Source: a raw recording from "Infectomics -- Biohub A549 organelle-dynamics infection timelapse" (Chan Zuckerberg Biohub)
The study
Live human lung adenocarcinoma A549 cells carrying a fluorescent organelle reporter and a viral-infection sensor are imaged in 3D over time on Mantis, a label-free and light-sheet microscope, with or without virus. With this marker there are six Zika fields (MOI 5, C2) and six uninfected control fields (C1).

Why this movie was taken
It is one Zika field of a systematic collection, not chosen for what it shows. Top: fluorescence, green = G3BP1 (cytosolic; gathers in stress granules), magenta = mCherry infection sensor. From general knowledge, not the record, such sensors are anchored in the endoplasmic reticulum and move into the nucleus once cut by the viral protease. Bottom: label-free phase, same field, one plane. 66 frames, 30 min apart, nominally 3.5 to 36 h after infection; 0.186 µm per pixel. Frames 44-45 are empty (black). Fluorescence is a projection that may miss part of the cells' depth, at gamma 0.7 and fixed contrast; bright parts can saturate. Bleaching, drift and focus are uncorrected. Fields of one well can overlap.

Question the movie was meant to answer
Do the distributions of G3BP1 and the sensor, and the cells' shape and number, change over the recording, and if so when and in which cells?

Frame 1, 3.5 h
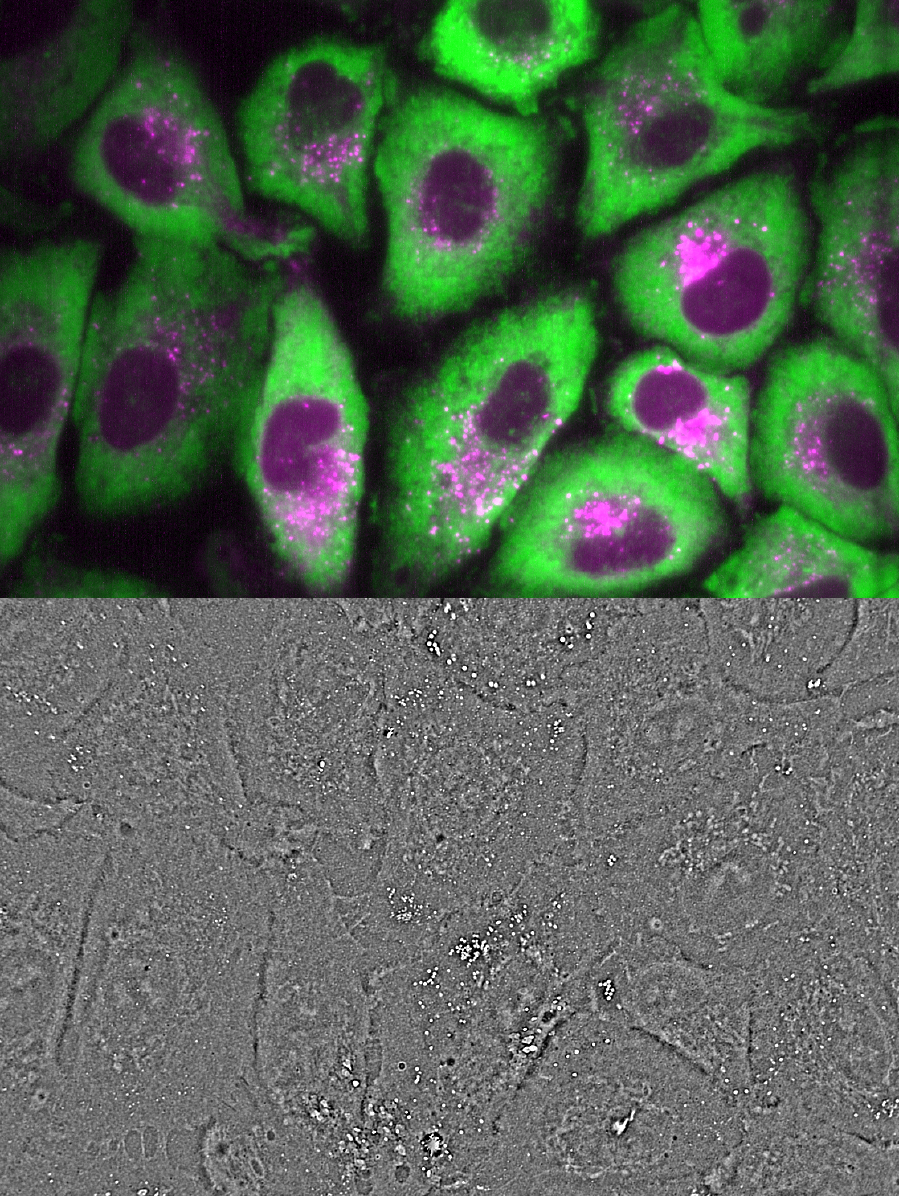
These are A549 lung epithelial cells a few hours after exposure to Zika virus. In other work, Zika enters by endocytosis, and its RNA is translated at the endoplasmic reticulum into a polyprotein that the viral NS2B-NS3 protease helps cut up while the ER membrane is remodelled into replication sites. The sensor is presumably cut by this protease, freeing mCherry to enter the nucleus. G3BP1 is a cytosolic RNA-binding protein that condenses with stalled mRNAs into stress granules when translation initiation is blocked, for example by PKR sensing double-stranded RNA. Flaviviruses often suppress that response, so either outcome is informative.

At 3.5 h the cells look unstressed. G3BP1 fills the cytoplasm smoothly and is excluded from nuclei, with no granules, although its level varies between cells. The sensor sits mainly in puncta and dense clusters beside the nucleus, a pattern less like an ER network than like lysosomes or Golgi, where stable mCherry probably accumulates. Nuclei already carry a faint sensor signal; this is probably baseline, since little protease is expected so early, so infection should be judged by a rise above it. In phase, the cells are flat, spread and closely packed, with refractile granules, perhaps lipid droplets or lysosomes, and no clear rounding or death.

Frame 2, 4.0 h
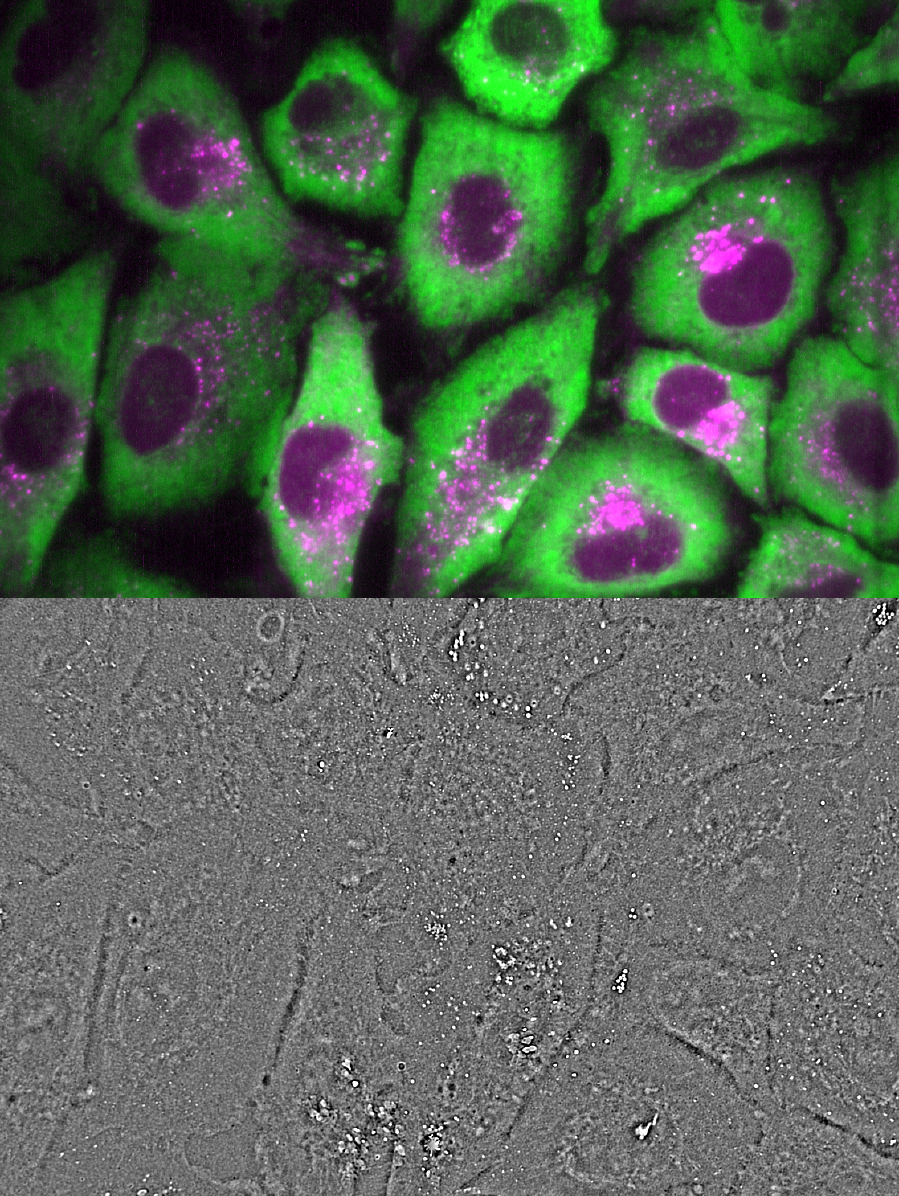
The cells are still in a pre-response state: over this half hour they crawl and shuffle organelles, but neither infection readout has switched. G3BP1 stays diffuse in the cytoplasm with no granules, so there is no sign of a translation-arrest response. Nuclear sensor signal has not clearly risen in any cell, which fits too little viral protease to detect, though it cannot show which cells have taken up virus.

The sensor puncta have rearranged. In the upper central cell they now look larger and gather closely around the nucleus, and in neighbouring cells the dense clusters resolve partly into separate round bodies. This strengthens the lysosome or late-endosome reading, since such vesicles are carried along microtubules within minutes, but a focus change could add to the effect. The elongated cell narrows at one end and pushes out a blunt side protrusion, probably ordinary actin-driven motility. Most of the common displacement of the cells is drift, and none rounds up or dies.

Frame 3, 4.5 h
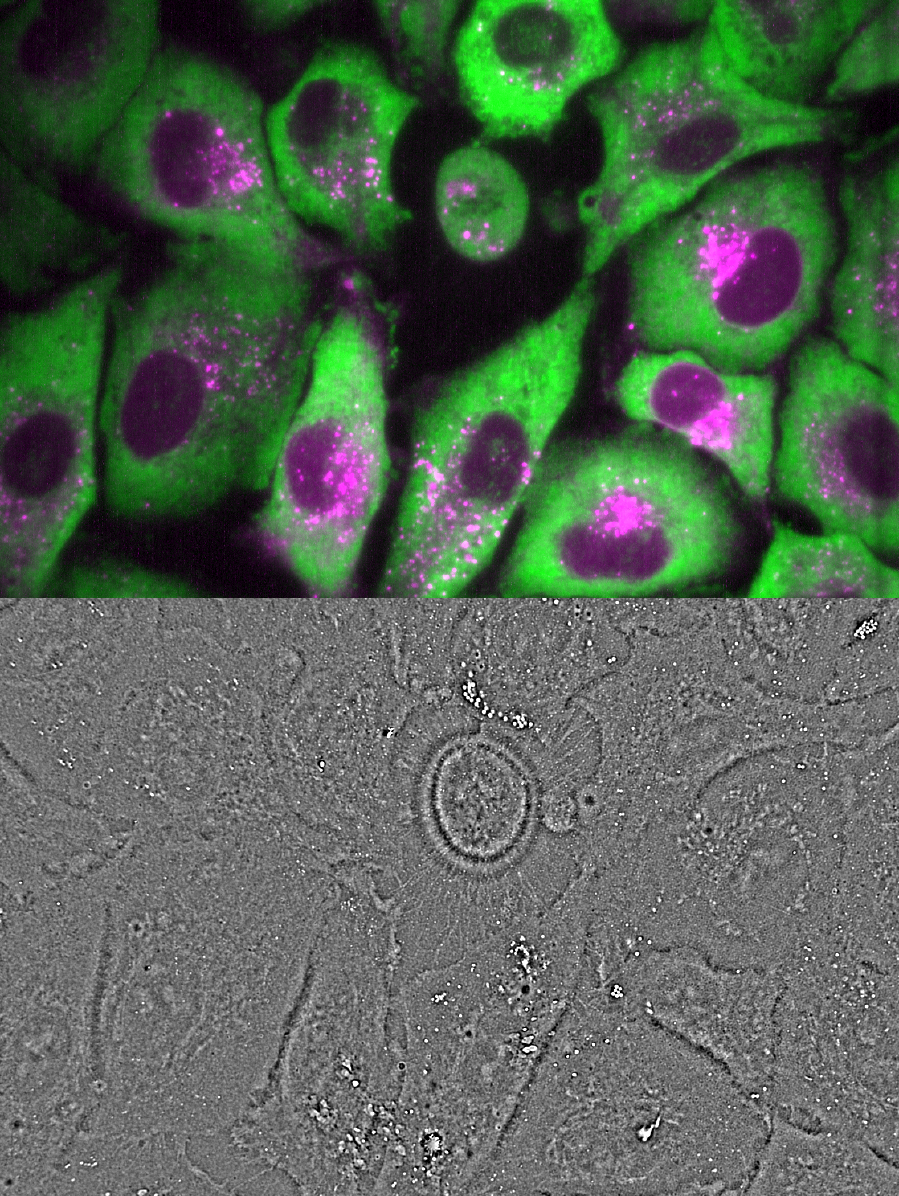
The upper central cell has most likely entered mitosis: within 30 minutes it detached most of its spread margin and rounded into a smooth, compact oval, leaving bare substrate around it. Fine radial lines in phase are probably retraction fibres, which in other adherent cells stay anchored during mitotic rounding and later guide respreading. G3BP1 now fills nearly the whole cell with no sharp nuclear outline, as expected once the nuclear envelope breaks down; a slightly dimmer centre may be the chromosomes. The sensor puncta have split into groups on opposite sides. Early apoptosis is less likely, since the cell itself has a smooth edge without fragmentation, though a small bleb-like body lies beside it. Division would settle it.

The tight perinuclear ring of puncta at 4.0 h, earlier read as routine organelle transport, may instead have been prophase.

The other cells keep diffuse G3BP1 and show no clear nuclear sensor rise, so this rounding is not evidence of infection.

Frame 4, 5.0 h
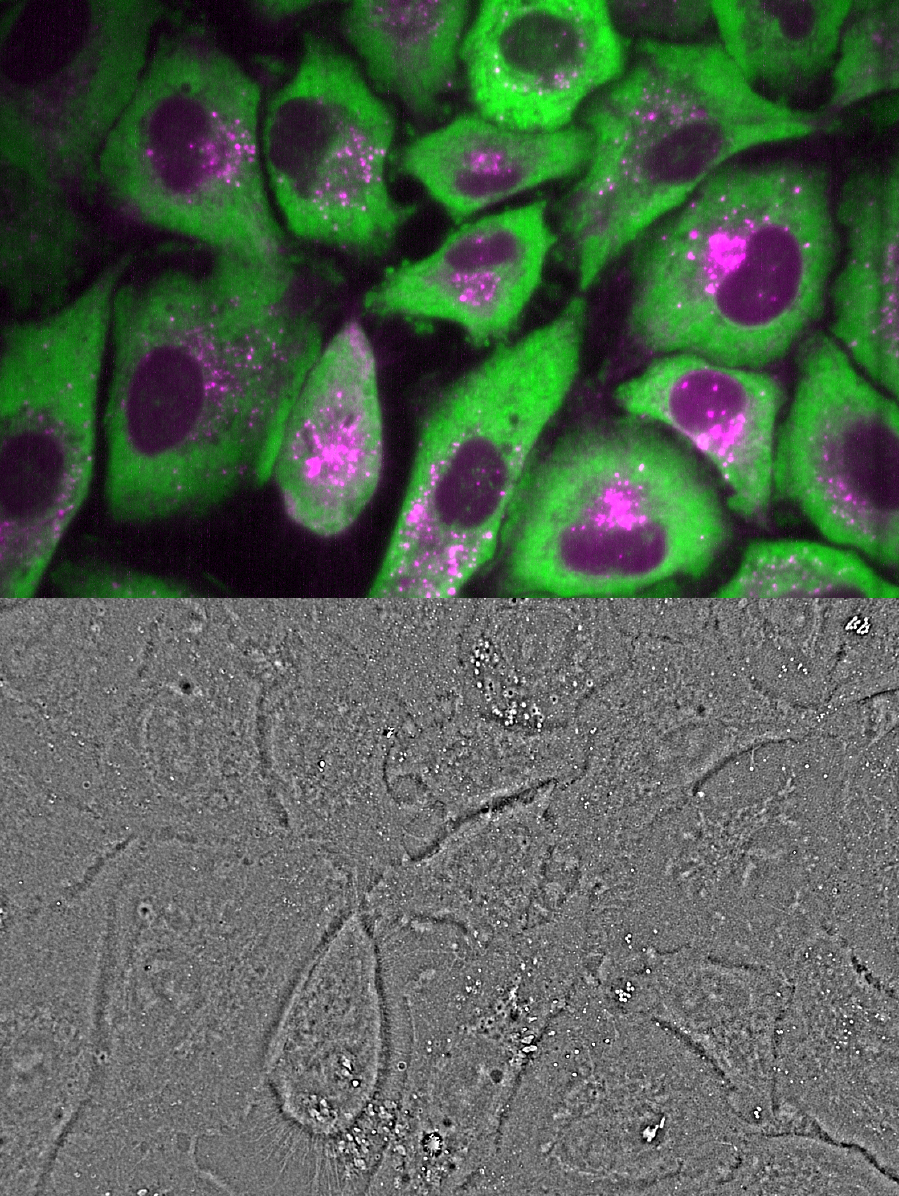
The rounded cell has divided, settling the 4.5 h question in favour of mitosis. Two daughters now fill its place, already flattening and with G3BP1-free nuclei again, so chromosome separation, cytokinesis and nuclear envelope reassembly all fell within about 30 minutes. Their nuclei face each other across the division plane, while the sensor puncta cluster on the far sides. The two groups seen at 4.5 h were therefore probably vesicles gathered near the spindle poles, which left each daughter with a share. Small blebs at the lower daughter's edge fit respreading.

A second cell, just below and to the left, is probably entering mitosis. It has retracted into a smooth teardrop with retraction fibres, its nuclear outline has gone, and G3BP1 and diffuse sensor mix throughout. Puncta lie in radial streaks between dark gaps, perhaps along spindle microtubules and around condensed chromosomes. This loss of compartments is not sensor cleavage.

Elsewhere, G3BP1 remains diffuse and nuclear sensor shows no clear rise.

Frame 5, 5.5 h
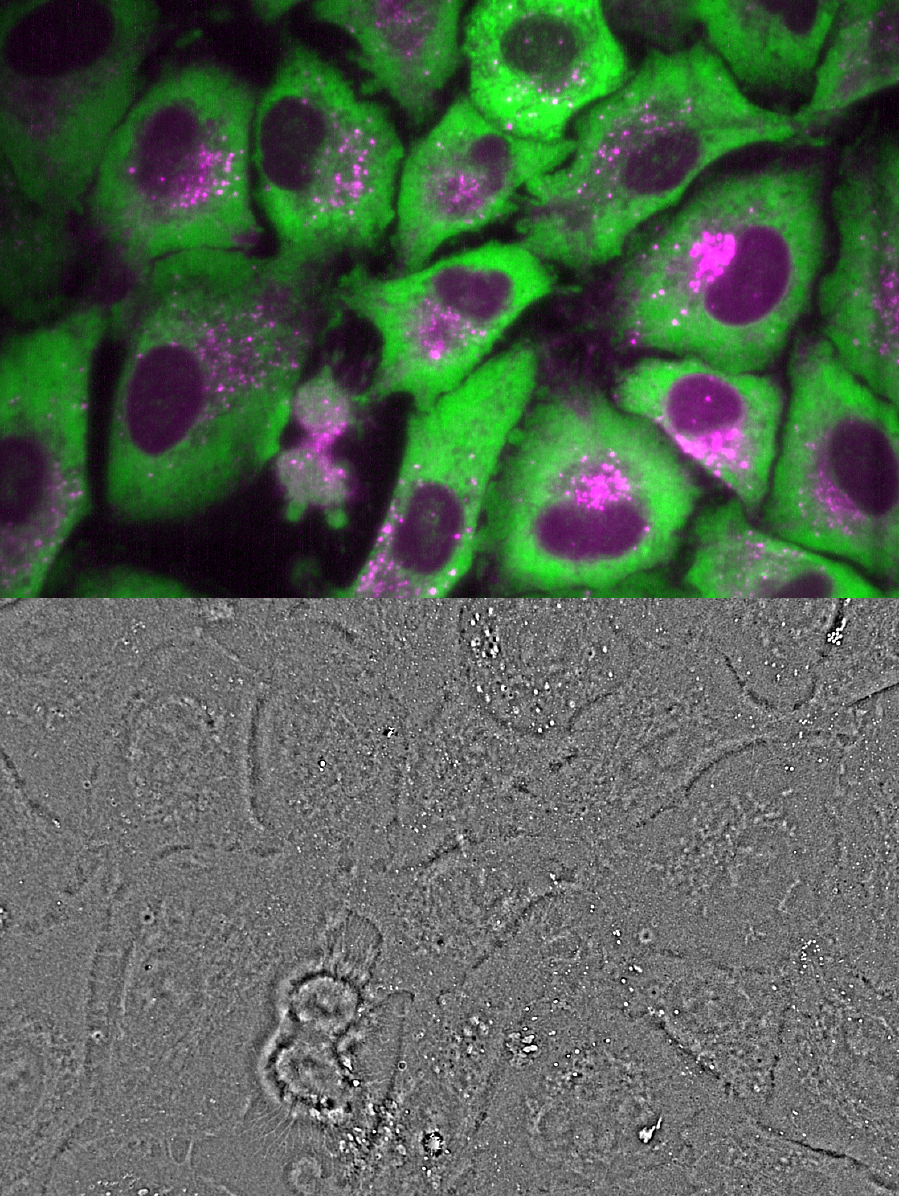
The teardrop cell is now dividing, supporting the 5.0 h reading of mitosis. It has become two rounded lobes of similar size joined at a narrow waist, as expected when an actomyosin ring constricts the equator. Small blebs protrude from the far end of the lower lobe; in other cells, polar blebs release cortical pressure during cytokinesis. Neither lobe shows a G3BP1-free nucleus, so the envelopes have probably not re-formed, although these taller cells may extend beyond the imaged depth, which could also explain their dim fluorescence. Sensor puncta crowd the waist rather than the far sides, so vesicle placement differs from the first division. Blebbing death is less likely given the paired lobes, but respreading would settle it.

The earlier daughters continue into interphase. The lower one has lost its blebs and spread; the upper has turned its nucleus to one side of its puncta, probably repositioning its centrosome.

G3BP1 elsewhere stays diffuse, and nuclear sensor shows no clear rise.

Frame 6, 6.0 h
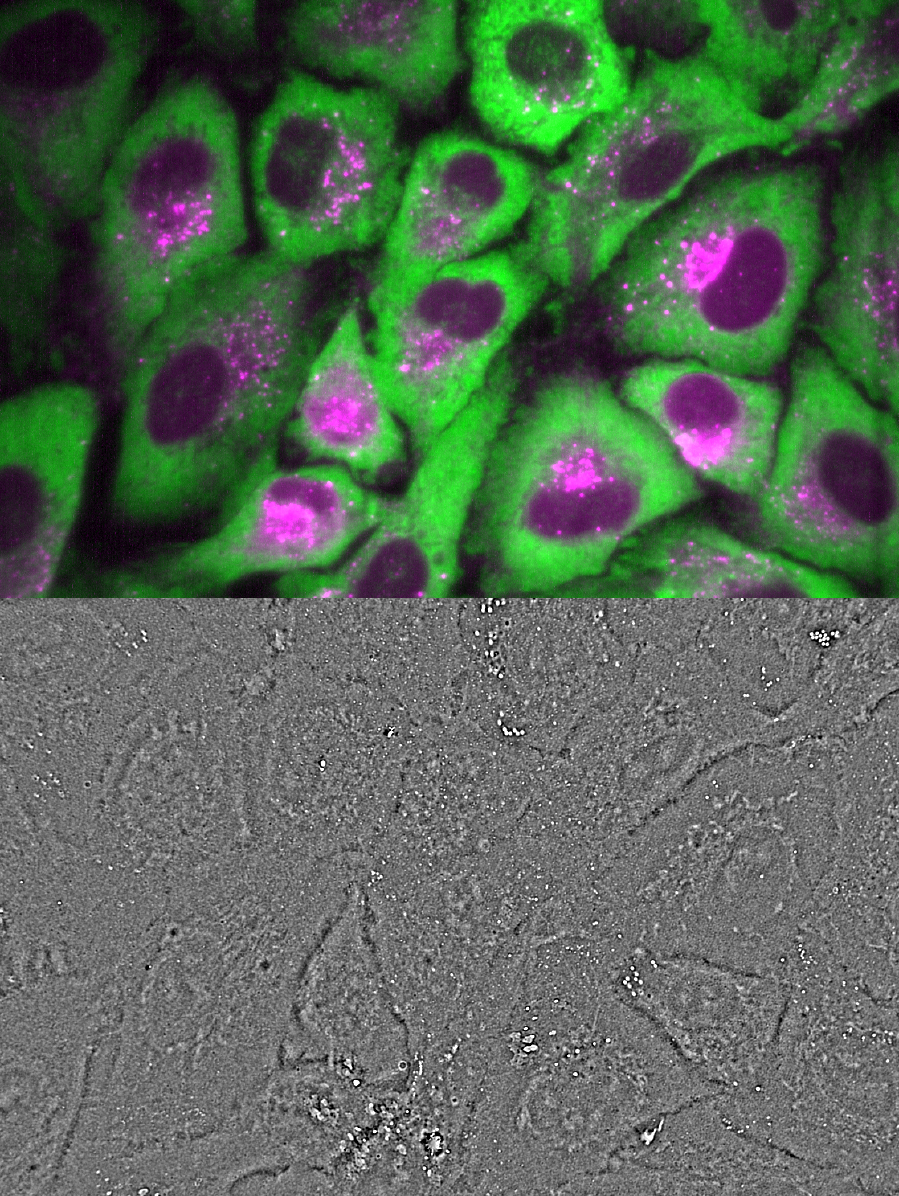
The teardrop cell has completed division, and the respreading of both halves rules out the blebbing death considered at 5.5 h. The upper daughter has flattened into a triangle with a pointed tip. The lower one has spread into a broad cell reaching into the bare substrate, and the blebs are gone, as expected when cortical tension falls and adhesions re-form. Their fluorescence has recovered within 30 minutes, too fast for new protein alone, so the dimness at 5.5 h was probably rounded cells extending beyond the imaged depth.

The lower daughter has a G3BP1-free nucleus again, with sensor puncta massed mainly on the side away from its sister. In the upper daughter, puncta and diffuse sensor overlie the likely nuclear region; overlap in a still-thick cell explains this better than cleavage.

The first pair keeps spreading, and its lower member's nucleus is notched, probably still reshaping after mitosis. G3BP1 remains granule-free, and no other nucleus shows a clear sensor rise.

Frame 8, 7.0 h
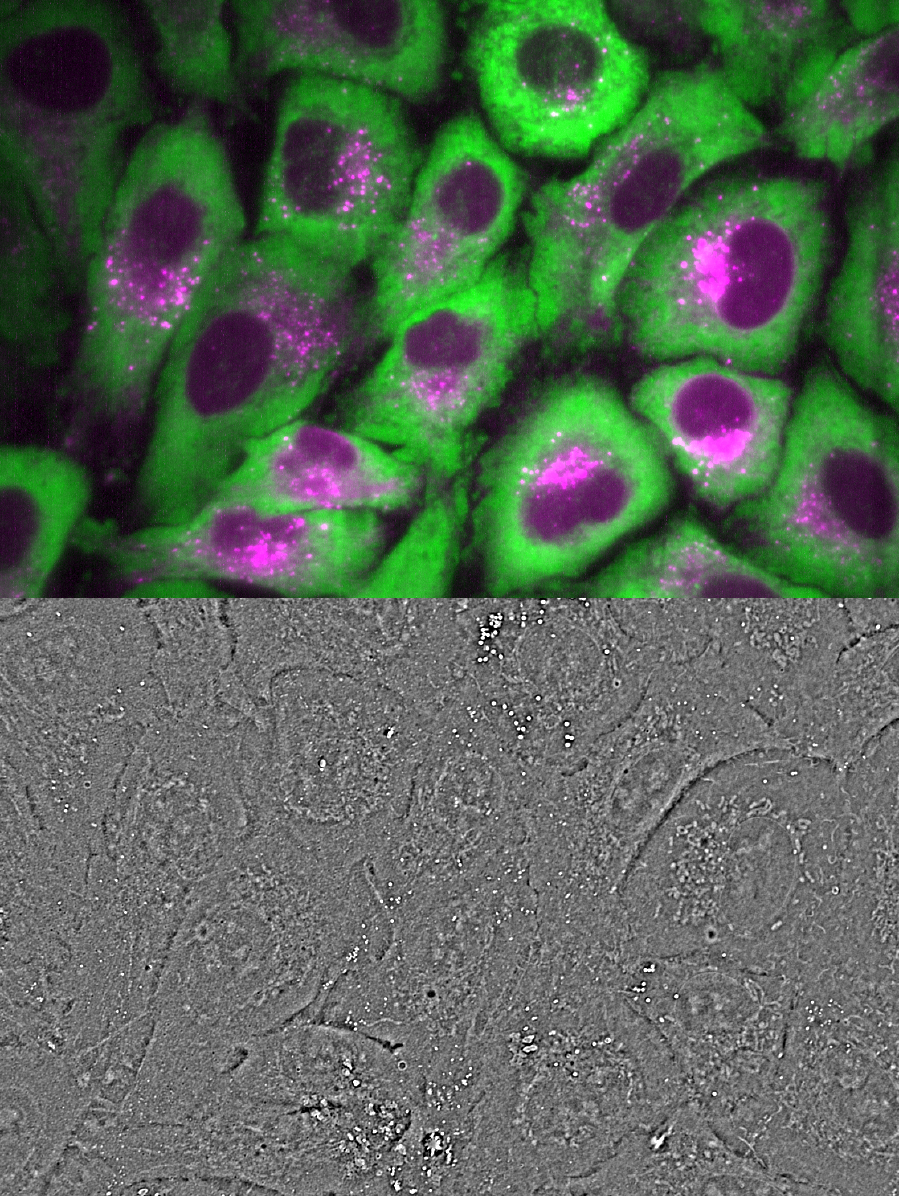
The second pair of daughters is finishing its return to interphase. The upper one has lost its pointed tip, flattened and lengthened alongside its sister, and now has a distinct G3BP1-free nucleus with sensor puncta massed on one side. The diffuse sensor that lay over this region, still there at 6.5 h, has given way to a nucleus resembling its neighbours', supporting overlap in a thick cell rather than cleavage, which should have left mCherry inside the nucleus. Both sisters' nuclei are still indented beside the puncta, probably where the centrosome and its vesicles press on a soft, newly formed envelope.

The lower member of the first pair has spread with a ragged margin, and its deeply notched nucleus is becoming more compact, as expected if the envelope is still remodelling.

The brightest G3BP1 cell has become rounder but keeps a clear nucleus, so it has not entered open mitosis. Its mottled cytoplasm probably reflects organelles excluding G3BP1, since no discrete granules stand out. No cell shows a clear infection or stress response.

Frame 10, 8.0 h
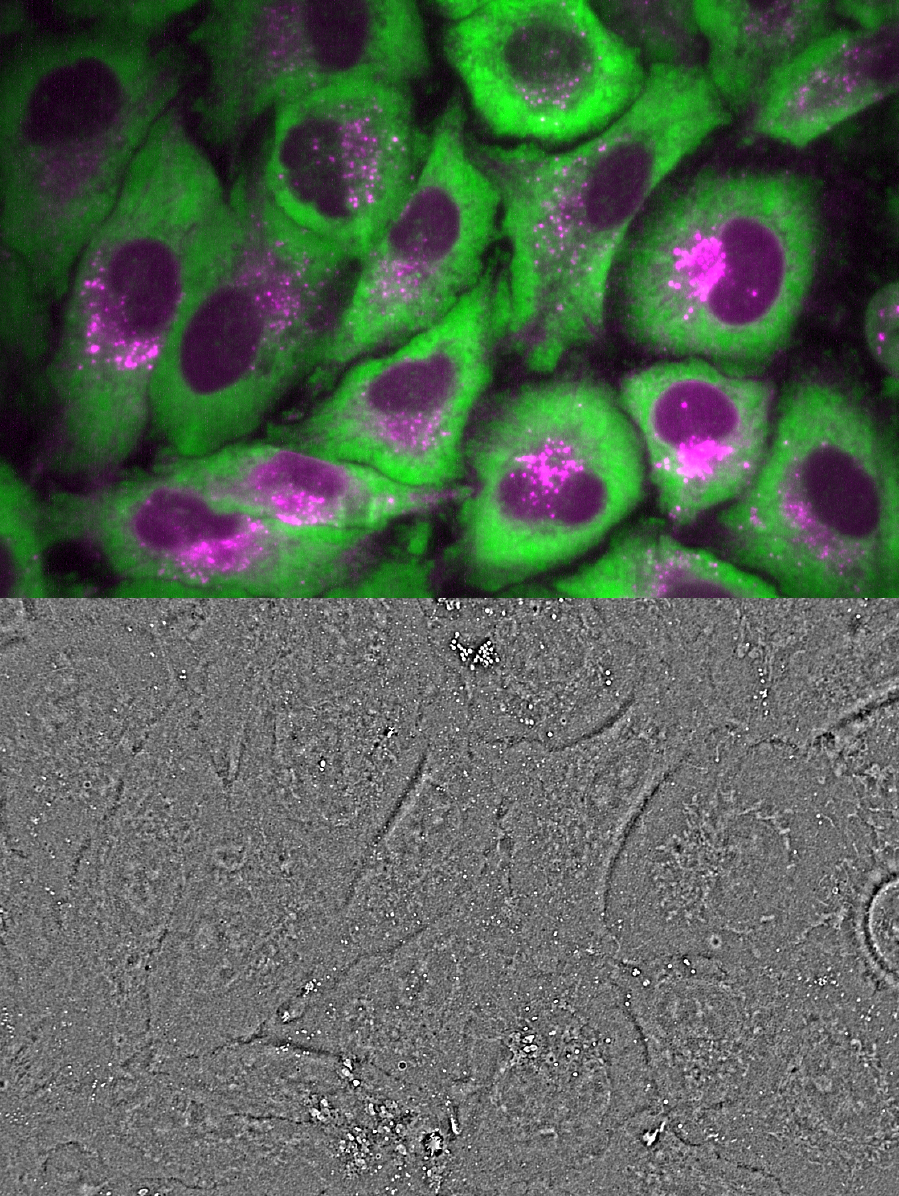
A cell at the right-hand edge of the field has probably entered mitosis. Still spread at 7.5 h, by 8.0 h it has pulled into a smooth ball with a sharp phase boundary, leaving bare substrate and fine radial strands, probably retraction fibres. Most of it lies outside the field, so early death remains possible until it divides, respreads or fragments.

In the interphase cell at lower centre, sensor puncta move stepwise into a deepening nuclear notch, leaving two lobes. Microtubule motors gathering vesicles around the centrosome could indent the nucleus this way; in other cells this can also precede envelope breakdown, but this envelope is intact.

The lower member of the first pair now has a smoother nucleus, supporting post-mitotic remodelling. Mottling has faded in the brightest G3BP1 cell, which argues against stable granules. One small cell with a heavy sensor cluster has a slightly brighter nucleus, too slight to call cleavage.

